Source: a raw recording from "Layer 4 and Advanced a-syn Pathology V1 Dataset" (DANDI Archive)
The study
Alpha-synuclein preformed fibrils, which seed Lewy-like aggregates, were injected into mouse primary visual cortex (V1), and neuronal calcium was later imaged there in vivo, in layer 4 at 3-6 months and in Thy1-jRGECO1a mice at 11-13 months.

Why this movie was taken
It is one of many recordings made to follow V1 activity at an advanced stage. Nobody chose it for its content, so it may be uneventful. It shows live Thy1-jRGECO1a mouse 1235, 11 months after injection; the file does not say whether it got fibrils or was a control. jRGECO1a is a red calcium indicator in excitatory neurons that brightens when they fire; it does not label aggregates. Left: two-photon fluorescence, fixed contrast. Right: rise above each pixel's 30th percentile in this clip, black 0% to white +43%; fine speckle is noise and embossed edges are tissue motion. The run is labelled DG, read as drifting gratings; stimulus times are not stored. The clip is 150 frames over 59.6 s, from raw frames 252-851 of 1500 at 10 Hz, four averaged per frame, rigidly aligned and smoothed, so brief events are blurred. Scale and depth are not given; the picture may be rotated or mirrored.

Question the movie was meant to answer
What activity, if any, do excitatory neurons in this V1 field show during a visual stimulation run, where and when?

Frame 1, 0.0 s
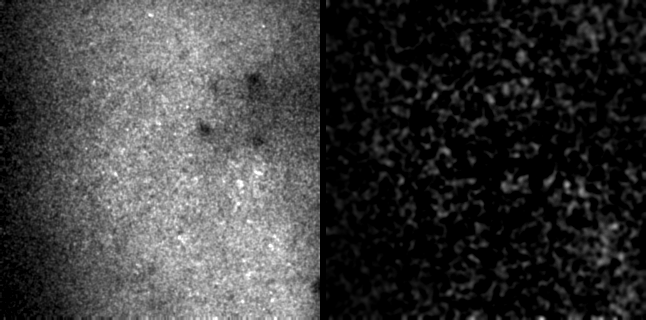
Excitatory neurons of the mouse primary visual cortex carry the calcium indicator jRGECO1a here. When such a cell fires, voltage-gated channels admit calcium, the indicator binds it and brightens within tens of milliseconds, then dims over several hundred milliseconds as pumps clear the calcium. In healthy V1, drifting gratings drive sparse subsets of these cells according to orientation and direction, against a background set by locomotion and arousal. Alpha-synuclein aggregates, if this mouse received fibrils, could disturb that by impairing synapses or excitability, but neither treatment nor aggregates can be read from this signal.

At this moment the population looks close to its resting level. Fluorescence is spread through a fine-grained neuropil, the mesh of dendrites and axons, with few resolvable cell bodies. The small dark gaps are probably blood vessels, which exclude the indicator. A few compact bright spots cluster just beside them; they could be small processes, parts of somata, or the lysosomal indicator deposits known from long-term jRGECO1a expression, so brightness alone does not mean firing. The change map shows only faint, scattered rises, slightly stronger near that cluster, and none is convincingly the shape of a cell. No stimulus response can be claimed yet.

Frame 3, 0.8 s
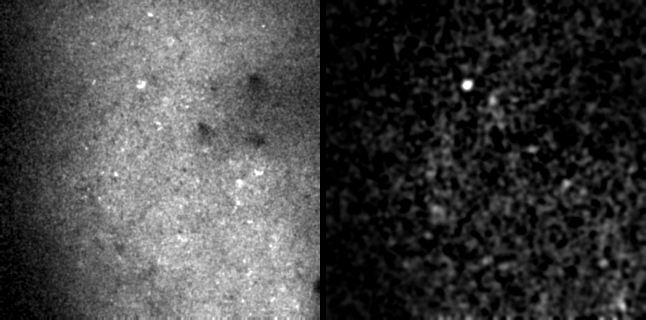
One excitatory neuron, or one of its thick dendrites, has become active, giving the first convincing calcium event of the clip. A compact profile on the far side of the vessels from the bright cluster was indistinct at the start, brightens by 0.4 s and at 0.8 s stands about 50% above its surroundings, beyond the top of the change scale. Each frame averages 0.4 s and is blended with its neighbours, so a climb over two frames cannot by itself separate one spike from a train; the size of the rise makes a burst of action potentials more likely, with calcium entering faster than pumps remove it. Motion is a poor explanation, since the bright spots beside the vessels hold their place and brightness.

A small neighbour and a more diffuse patch farther away also rise weakly in both later frames, possibly other active cells or neuropil. Most of the field has lifted by only about 4%. Such sparse activation would suit a tuned response to a grating, but spontaneous firing fits equally well without stimulus times.

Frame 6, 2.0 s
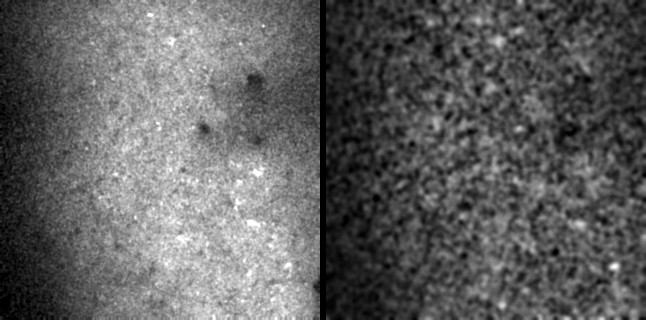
The network shifts from one isolated calcium event to a widespread rise. The first active neuron or dendrite stays bright at 1.2 s, fades by 1.6 s and is lost in the background at 2.0 s, as expected if its burst ended and pumps cleared the calcium. A second profile, farther from the bright cluster, rises at 1.2 s, is clearest at 1.6 s and weakens by 2.0 s. It resolves as a bright ring around a dark centre, probably a soma whose nucleus lacks the indicator. Another, beyond that cluster, strengthens at 1.6 to 2.0 s. These staggered peaks suggest different cells or processes firing in turn.

Meanwhile the neuropil brightens by about 15% across the field by 1.6 s and stays raised. Tissue shaded by the vessels rises at least as much in proportion, although it looks weaker in the change map because dim tissue is toned down there. Many dendrites and axons carrying modest calcium rises together could produce this, through visual drive or an arousal change. The field moves by only a fraction of a profile's width, but some spots change in appearance, so a small focus shift may add to local differences.

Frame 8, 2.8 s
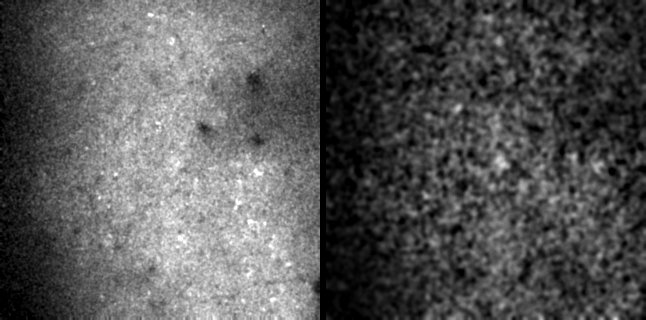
The widespread neuropil rise is past its peak but still largely present. It falls from about 15% above rest at 1.6 s to about 11% at 2.8 s, most visibly around the vessels and toward the field's edges, while the tissue below them keeps more of it. In mice of this kind, jRGECO1a signals in cell bodies halve within about 0.1 to 0.2 s once firing stops [PMC6181368], so a rise that lingers for more than a second means that dendrites and axons are still receiving calcium, and that the shared drive is waning rather than finished. The active profile beyond the bright cluster dims at 2.4 s and is gone by 2.8 s, sooner than the neuropil around it.

As these fade, a compact patch near the vessels, on the side away from the cluster, stands out at 2.8 s. It may be a newly firing cell or dendrite, but one averaged frame cannot establish that. Some bright spots change shape slightly, so a small focus change could contribute locally, though it would not account for a field-wide decline.

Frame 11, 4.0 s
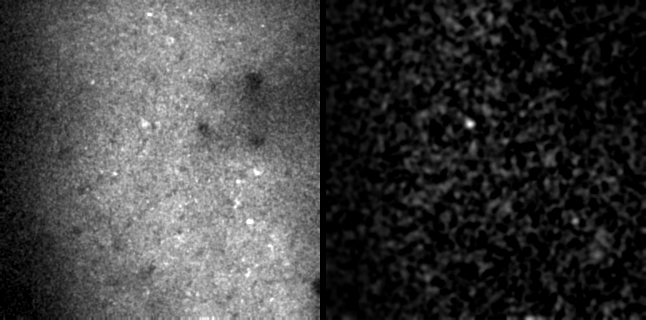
The population has returned close to rest, and activity is again confined to isolated cells or processes. The widespread neuropil rise shrinks at 3.2 s and is nearly gone by 3.6 s, having stayed above half its peak for about 2 s, as expected if shared drive ended and pumps cleared calcium from dendrites and axons. Several persistent bright spots change together between 3.2 and 3.6 s, however, with one fading and another sharpening, so slight tissue movement may exaggerate the last part of this drop.

The patch near the vessels noted at 2.8 s lasts through 3.2 s before disappearing by 3.6 s. That persistence favours a brief calcium event, though its loss coincides with the movement.

A different compact profile, farther from the bright cluster, is faint at 3.6 s and strong at 4.0 s while neighbouring landmarks hold steady. A neuron or thick dendrite has probably begun firing there. It lies several profile widths from the first event, whose own site stays quiet, so it is a separate structure, although both could belong to one cell. Any link to a grating is unclear.

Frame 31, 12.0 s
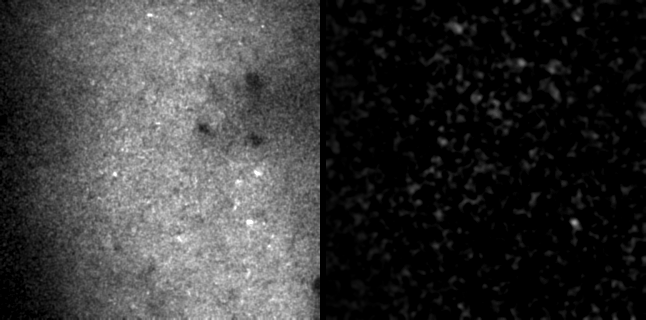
The neuropil goes through two more shared calcium rises and then settles below its level at 4.0 s. The first climbs slowly from 4.4 s, peaks about 7% above rest near 6.4 s and fades by 7.6 s. Activity is low at 8.0 to 9.2 s. The second lifts most of the field at 10.0 to 10.4 s, by about 8%, and has collapsed by 11.2 s, to some 4% below rest. With the wave at 2 s, the peaks fall roughly 4 s apart. Shared excitatory input that repeatedly loads many dendrites and axons with calcium could produce this; three waves only hint at a rhythm, which repeated gratings would explain, but arousal remains possible.

Local firing follows its own timing. The profile that began at 4.0 s stays bright to 4.8 s and then goes quiet. The site beyond the bright cluster that rose at 1.6 to 2.0 s brightens again at 10.0 to 10.4 s, and a profile on the far side of the vessels peaks at 10.8 s, as the wave collapses, probably another neuron or dendrite.

Focus still matters: the ring-like soma visible at 4.0 s is lost at 12.0 s, and the spot rising then coincides with a persistently bright structure, so it is not clear evidence of firing.

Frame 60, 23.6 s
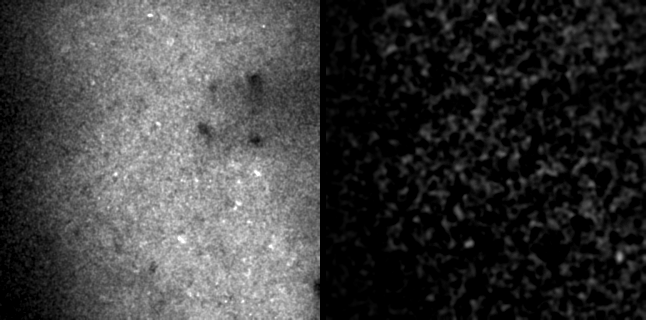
The neuropil goes through three more shared calcium rises and is most of the way back toward rest at 23.6 s. The first has two crests, at 13.6 and 15.2 s, about 12% and 10% above rest. The second peaks near 18.4 s at about 12% and drops to about 6% below rest by 20.0 s. The third builds from 20.8 s, holds from 21.2 to 22.4 s at about 8%, and fades by 23.2 s; tissue around the bright cluster leads, while vessel-shaded tissue peaks only at about 22.0 s. Counted from the start, six waves have come on average about 4 s apart, which favours a regularly repeated input such as gratings over irregular arousal, though no stimulus times confirm it.

The strongest local event is on the far side of the vessels, where the site that flickered at 10.8 s reaches about 50% above its surroundings at 15.2 s and stays raised to 16.4 s, after the neuropil has fallen: probably a neuron or dendrite in a sustained burst. A nearby site brightens at 15.2 s and again near 19.2 s, each time as a wave subsides. Two more profiles there peak at 21.2 s and soon fade. A small focus shift makes the late faint spots uncertain.

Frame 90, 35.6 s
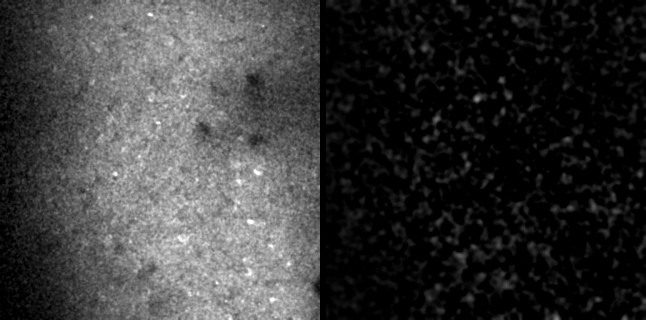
The neuropil keeps cycling, with three more shared calcium rises about 4 s apart, and returns to rest. The first climbs slowly from 24 s, peaks near 26.0 to 26.4 s about 8% above rest and falls to about 7% below it by 27.6 s. The second peaks at 30.4 s. The third begins at 33.2 s, is raised over most of the field at 33.6 to 34.8 s and fades by 35.2 s. A regularly repeated excitatory input, such as gratings, would load many processes together in this way and then let pumps clear them.

Some cells fire off the beat. A profile beyond the bright cluster peaks at 24.0 s, when the neuropil is quiet, and the ring-like soma brightens from 24.4 to 25.6 s, ahead of the crest, although its visibility also depends on focus. The site that trailed the waves at 15.2 and 19.2 s brightens again at 31.2 s and weakly at 35.2 s, as the neuropil falls, so it may be a cell driven late in each cycle or at stimulus offset.

In the last wave, two profiles beside the vessels appear by 33.6 s, one at the place of the patch seen at 2.8 s, and a third, farther off, at 34.0 s: probably separate neurons or dendrites.

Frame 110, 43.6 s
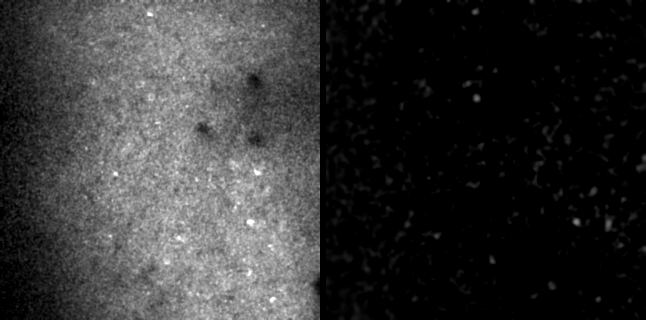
The neuropil goes through the two strongest shared calcium rises so far, then settles below its level at 35.6 s. The first starts at 37.6 s and peaks at 38.4 s, about 16% above rest; it lingers on the far side of the vessels from the bright cluster through 39.6 s and is over by 40.8 s. The second lifts the whole field from 41.6 s, including vessel-shaded tissue, peaks at 42.0 s at about 15% and collapses by 43.2 s. Their peaks lie 3.6 s apart, in step with the roughly 4 s cycle, so the rhythm holds while the drive or its gain becomes larger, perhaps through another grating direction or higher arousal.

Compact profiles are unusually prominent. One on the far side of the vessels rises strongly in both waves, at 38.8 and 42.4 s. A neighbour is already bright at 35.6 to 37.2 s, while the neuropil rests, and again from 40.8 s, staying slightly raised at 43.6 s. Near the cluster, one site peaks at 40.8 s, between waves, and another at 42.0 to 42.8 s.

Several landmarks appear near 36 s and vanish by about 43 s, so a slightly different focal plane probably helps reveal some of these sites, but explains poorly why their brightness rises and falls.

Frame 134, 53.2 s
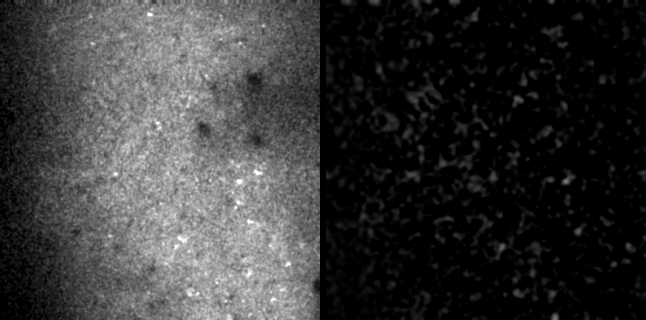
The neuropil goes through two more shared calcium rises, still about 4 s apart, and has nearly returned to rest. The first builds from 45.2 s and peaks at 46.4 s, about 9% above rest. The field then falls to its lowest level of the clip at 49.2 s, about 11% below rest; a pause in ongoing activity or a brief tissue displacement could cause that. The second rise recovers from this trough, is up over most of the field by 50.4 to 50.8 s, only about 5% above rest, and declines gradually through 52.4 s, which suggests waning shared drive.

The clearest local firing comes while the field is quiet. At 44.0 to 44.4 s, with the neuropil still below rest, three separate profiles brighten by roughly 30 to 40% over their surroundings. One is at the site of the very first event, so that neuron or dendrite probably fired again; another stays raised to about 46 s. Such firing between waves is not simply neuropil glow.

The recurring site beyond the bright cluster rises at 49.6 s, early in the second wave, a profile near the field's edge peaks at 50.0 s, and the site active at 4.0 to 4.8 s brightens again at 50.8 s, probably a repeat event. Landmarks change from about 51.2 s, so focus may shape the decay.

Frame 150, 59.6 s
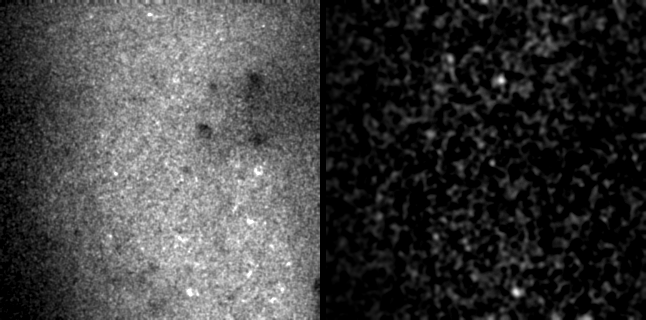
The neuropil goes through two more calcium rises on the same roughly 4 s cycle, and the clip ends as the second subsides. The first is the weakest of the clip, peaking near 54.8 s only about 2% above rest; it lasts longest on the far side of the vessels from the bright cluster and is gone by 56.8 s. The second starts at 58.4 s, lifts much of the field by 58.8 to 59.2 s, to about 5%, then drops by 59.6 s. Cluster landmarks dim or change from about 58.4 s, so displacement may contribute to it.

On the far side of the vessels, a compact profile appears at 56.0 s, extends into a short chain at 56.8 s and fades by 57.6 s, probably a dendrite or neuron firing for about a second. An oblique streak at 58.8 to 59.2 s may be a dendrite. The site that brightened as several earlier waves subsided emerges again at 59.2 s and strengthens as the neuropil falls, which favours a cell with consistently late timing. The rise beyond the cluster at 58.8 s recurs at a site that has brightened in many waves.

Overall, sparse local firing accompanies shared rises that keep a regular beat, as repeated gratings would produce; neither grating tuning nor an effect of pathology can be established.

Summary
Firing in excitatory V1 neurons admits calcium, which brightens jRGECO1a until pumps clear it. Here most of that signal comes from fine dendrites and axons, with few resolvable somata. The neuropil brightens together in 15 waves over the minute, peaking near 2, 6, 10, 14, 18, 22, 26, 30, 34, 38, 42, 46, 50, 55 and 59 s, on average about 4.1 s apart. Peaks range from about 2% above rest (55 s) to about 16% (38 s); the rise at 14 s has two crests, and several waves end with the field below rest. In proportion, vessel-shaded tissue rises about as much as the rest. This looks like periodic shared input.

Sparse compact profiles, probably neurons or thick dendrites, fire on top of these waves or between them, most clearly at 0.8, 4.0 to 4.8, 14.8 to 16.4, 24.0, 38.8, 42.4, 44.0 to 44.4, 50.0 and 56.0 to 56.8 s. Small focus shifts change landmarks, notably from about 36 to 43 s, and may reveal or hide some sites. Resting brightness drifts down by a few percent and the last three waves peak low, but bleaching or focus could explain that, and the field neither falls silent nor stays active.

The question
The movie answers this partly. It shows where and when activity occurs: field-wide neuropil rises lasting about 1 to 3 s on a 4 s cycle, plus sparse local events, many on the far side of the vessels from the bright cluster. Regularly presented gratings are a likely drive. In other work, V1 neuropil follows moving gratings more reliably than neighbouring cells and fluctuates together over at least 200 µm [PMC5519560]. Of five grating-labelled recordings compared here, including this one, three, two of them from this mouse, have a dominant cycle of 3.9 to 4.2 s. Two from other mice do not, and neither does a spontaneous-activity recording from this mouse a month later. The waves also scale with local baseline fluorescence, which argues against uniform stray light from a screen. Without stimulus times a visual response is still not proven, and tuning, treatment effects and pathology cannot be assessed.

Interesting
1. The waves keep their spacing but vary severalfold in peak height. Different grating directions or changing arousal could scale a common visual input. Confidence in the rhythm is high, in its cause moderate. Stimulus logs, blank-screen runs and pupil or running records would test it; a calcium-independent fluorophore would expose rhythmic motion.

2. One site on the far side of the vessels brightens about 1 s after the wave peak in roughly half the cycles, for example at 15.2, 19.2, 31.2, 39.2 and 59.6 s. It may be a cell that responds late or to stimulus offset. Confidence is moderate, since it was picked out from many sites and focus shifts could hide or reveal it. Traces sorted by stimulus onset and offset would test this.

3. Some profiles fire outside the shared rise, as at 4.0 to 4.8, 24.0 and 44.0 to 44.4 s, and the site of the first event, at 0.8 s, is active again at 44.0 s. They could be spontaneously active cells or cells tuned to a different part of the stimulus. Confidence that these are local calcium events is fairly good, but low on their cause. Faster imaging of identified somata, with stimulus times, would separate these possibilities.

